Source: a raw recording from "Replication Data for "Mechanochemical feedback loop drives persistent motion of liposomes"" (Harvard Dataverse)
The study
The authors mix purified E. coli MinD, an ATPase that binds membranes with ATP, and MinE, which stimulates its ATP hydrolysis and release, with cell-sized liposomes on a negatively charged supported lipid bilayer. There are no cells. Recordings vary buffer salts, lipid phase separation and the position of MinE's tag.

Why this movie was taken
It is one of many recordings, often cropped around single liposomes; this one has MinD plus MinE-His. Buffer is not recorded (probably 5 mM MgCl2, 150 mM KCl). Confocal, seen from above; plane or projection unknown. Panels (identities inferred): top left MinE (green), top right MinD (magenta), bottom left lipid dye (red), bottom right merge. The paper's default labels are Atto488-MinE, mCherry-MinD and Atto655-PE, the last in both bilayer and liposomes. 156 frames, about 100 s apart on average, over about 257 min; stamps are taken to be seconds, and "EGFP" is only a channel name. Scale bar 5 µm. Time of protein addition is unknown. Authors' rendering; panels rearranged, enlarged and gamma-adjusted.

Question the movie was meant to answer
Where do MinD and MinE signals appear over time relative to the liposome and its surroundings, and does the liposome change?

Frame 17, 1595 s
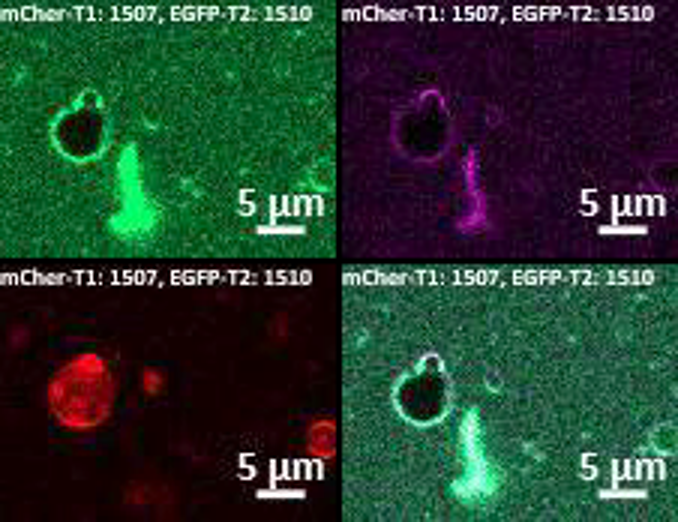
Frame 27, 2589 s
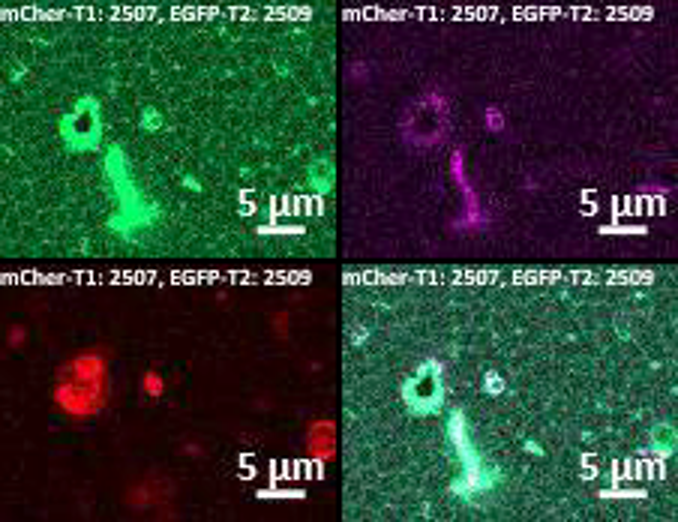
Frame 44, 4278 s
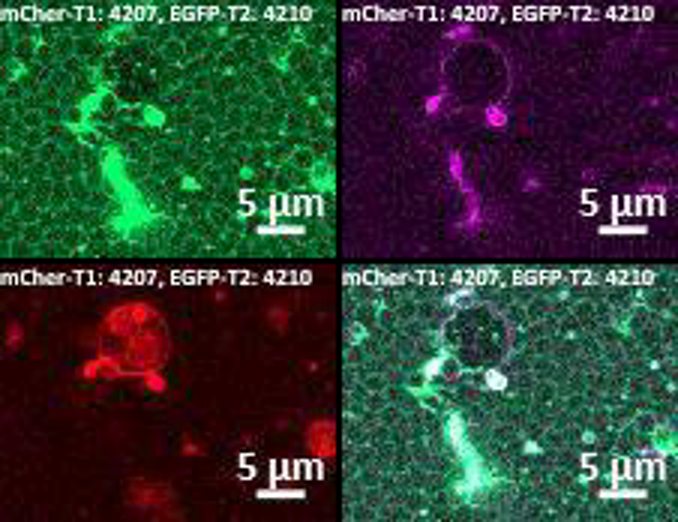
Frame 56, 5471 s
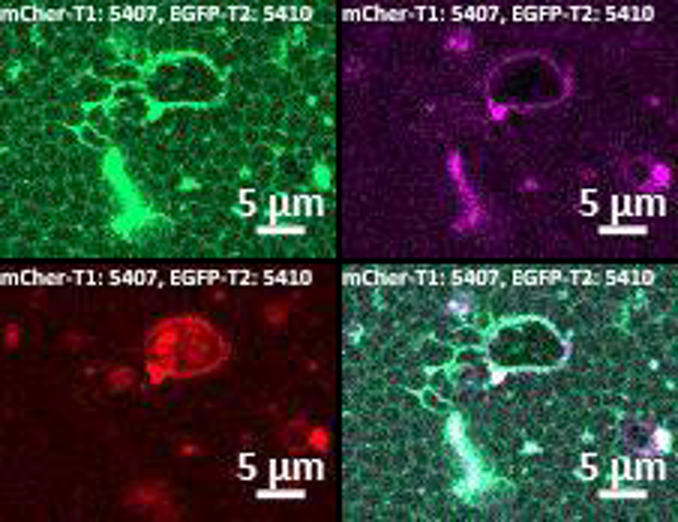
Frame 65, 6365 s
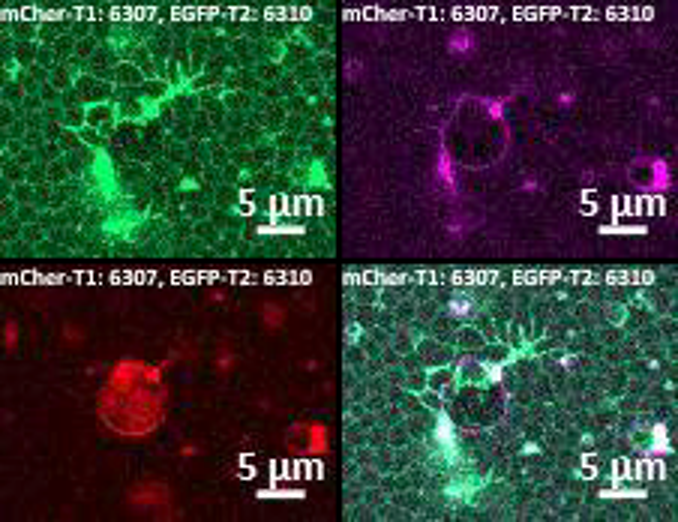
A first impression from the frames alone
Three rounds in which the liposome section narrows inside closing MinE, then reappears full-sized and displaced. Seen: MinE closes inward over hundreds to thousands of seconds while the lipid section shrinks (in round two from about 8 to 4 µm). Within one or two frames a round liposome about 7 µm across, with similar internal vesicles, sits 2.5-7 µm away and a MinE deposit stays behind (clock by 4107, about 6307 and 11008 s). Recovery of size argues against fluid loss, and the field-edge vesicle shows no matching shrinkage in the first two rounds, which argues against simple focus drift. Inference: MinE-rich material builds under the contact edge, lifts the liposome and it slips off, a load-and-release cycle rather than smooth gliding. Height is unseen, and the first event could be another vesicle arriving.

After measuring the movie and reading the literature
Liposome outline narrows three times, then hops
In one recording, the outline of a cell-sized lipid bubble narrowed three times as the bacterial protein MinE closed in beneath it, and each time it regained nearly its full apparent width 5-6 micrometres away within a few minutes; lifting off the surface is likely but was not seen directly.

What could not be tested comes first. This movie has no depth data, and no recording without MinE or ATP is long enough to compare. Lifting, and MinE as its cause, are therefore inferences.

What is seen is solid but narrow: 3 of 3 rounds in one liposome, 0 of 5 other movies. MinE closes in from the rim, the lipid section narrows (8.1 to 4.8, 8.7 to 6.1, 8.0 to 5.85 um), and within three or four frames a section of about 8 um lies 4.65-5.9 um away. The three largest single-frame steps in the movie are these hops. No further round follows in the last 65 min.

Is the liposome shrinking, or is less of it in the plane? Lipid signal falls by 63, 44 and 39% and then mostly returns, which excludes bleaching or shedding. The bilayer network stays sharp and moves by less than half a pixel, so the stage did not jump. MinE closure precedes lipid narrowing in all three rounds. Edge blur rises before each hop, but equal blur appears late without narrowing, so it supports lift clearly in two rounds only. The edge vesicle also narrows during round three, weakening it as a control there.

Could the rendering produce this? The plane or projection is unrecorded. The dark lumen in the MinE channel suggests an optical section near the bilayer; in a full maximum projection, narrowing would instead mean real shrinkage. Gamma, clipping (up to 11% of pixels) and compression affect sizes and sums, not micrometre jumps. The 100 s sampling hides each hop's path.

The sibling stacks help only in part. In 3345-1 MinE contracts to a ring beneath a liposome of steady projected size, but no hop follows. In 3364-1 a slightly narrow base over a MinE lump widens before a slide, yet settling and focus drift could do this. Fig-1 glides.

Three points narrow the load-and-release idea. The liposome also glided 5.2 um between hops one and two. After hop one it stays beside a small bright spot, about which hops two and three swing, so a tether may contribute. Hop three coincides with a 25% fall in background MinE and a coarser network.

I put contact loss or lift at 0.7 and MinE build-up as trigger at 0.4. The source paper could not be read; this file is probably its Extended Data Fig. 4. The nearest paper opened, PMC7986748, reports MinDE spreading flat vesicles by adhesion. What may be new is hopping after MinE closure, in one liposome. Fast z-stacks with matched no-MinE and no-ATP runs would decide it.

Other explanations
1. Tether pivot: a small MinD- and lipid-bright spot at (16-17, 12-12.5 um) holds its place through f41-118 (searched inside a 5.4 um box). The liposome centre is 7-8 um away before hop 1, 4.2 after, 1.2-1.8 just before hop 2, 3.8 after, 2.3 before hop 3 and 3.7-5.5 after; a lipid strand is visible at f43. Explains direction and perhaps release in 2 of 3 hops; does not explain round 1 narrowing. Contributor, 0.5, not exclusive.
2. Focus or stage change: against, steady network contrast and <0.5 px shift. For, in round 3: edge-vesicle narrowing, MinE fall, coarser mesh. <0.05 for all three rounds, 0.3 as a contributor to hop 3.
3. Another vesicle arriving (hop 1): against, old-site lipid falls 17.6 -> 9.9 -> 8.2 -> 4.7 (f41, 43, 44, 48) as the new section grows, and f43 shows continuity. 0.1.
4. True fluid loss and reswelling: against, recovery within a few frames with a jump; volume was not measured. 0.05-0.1.
5. Fast continuous glide off the patch, undersampled at 100 s: not excluded; Fig-1 reaches 0.93 um per 120 s and this liposome glided 5.2 um between hops. 0.35 for the hop step; it would leave narrowing unexplained.
6. Rendering: gamma, clipping and lossy compression alter absolute sizes and sums, but not the 5-6 um displacement.

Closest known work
Nearest opened: PMC7986748 (passages read). Same: MinDE, supported bilayer, adhesion, mechanical work on membrane, buffer with 5 mM MgCl2 and 150 mM KCl. Differs: repeated deformation and spreading of attached flat vesicles; no narrowing-and-hop of round liposomes in the passages read. Left as new, if not in the source paper: intermittent hops after inward MinE closure, in one liposome.
Source paper (no PMC id, not opened): same system and probably the same movie; title says persistent motion.
PMC12378535 (one passage read): light-switched adhesion motility; cites MinDE 'continuous motion'. Different proteins.
PMC12931262 (opened with a word search that matched nothing; abstract): stick-slip vesicles driven by an enclosed magnetic particle. Same: intermittent motion. Differs: drive, no Min proteins.

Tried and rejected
Refocus or stage jump: rejected for hops 1 and 2, a caveat for hop 3. Permanent lipid loss or bleaching: rejected, the signal returns (84% in round 2). Replacement vesicle: unlikely. A static lipid spot as focus control was too weak and variable. Edge blur as proof of lift: not sufficient, because late frames reach 0.94-0.95 without narrowing. Edge vesicle as a clean control: failed for round 3. Repeats in Fig-1 and 3345-1: none. 3364-1 as proof of lifting: downgraded. Deposit as permanent: its signal falls by 30-57% at the times measured. d90 diameter: noisy, not relied on.

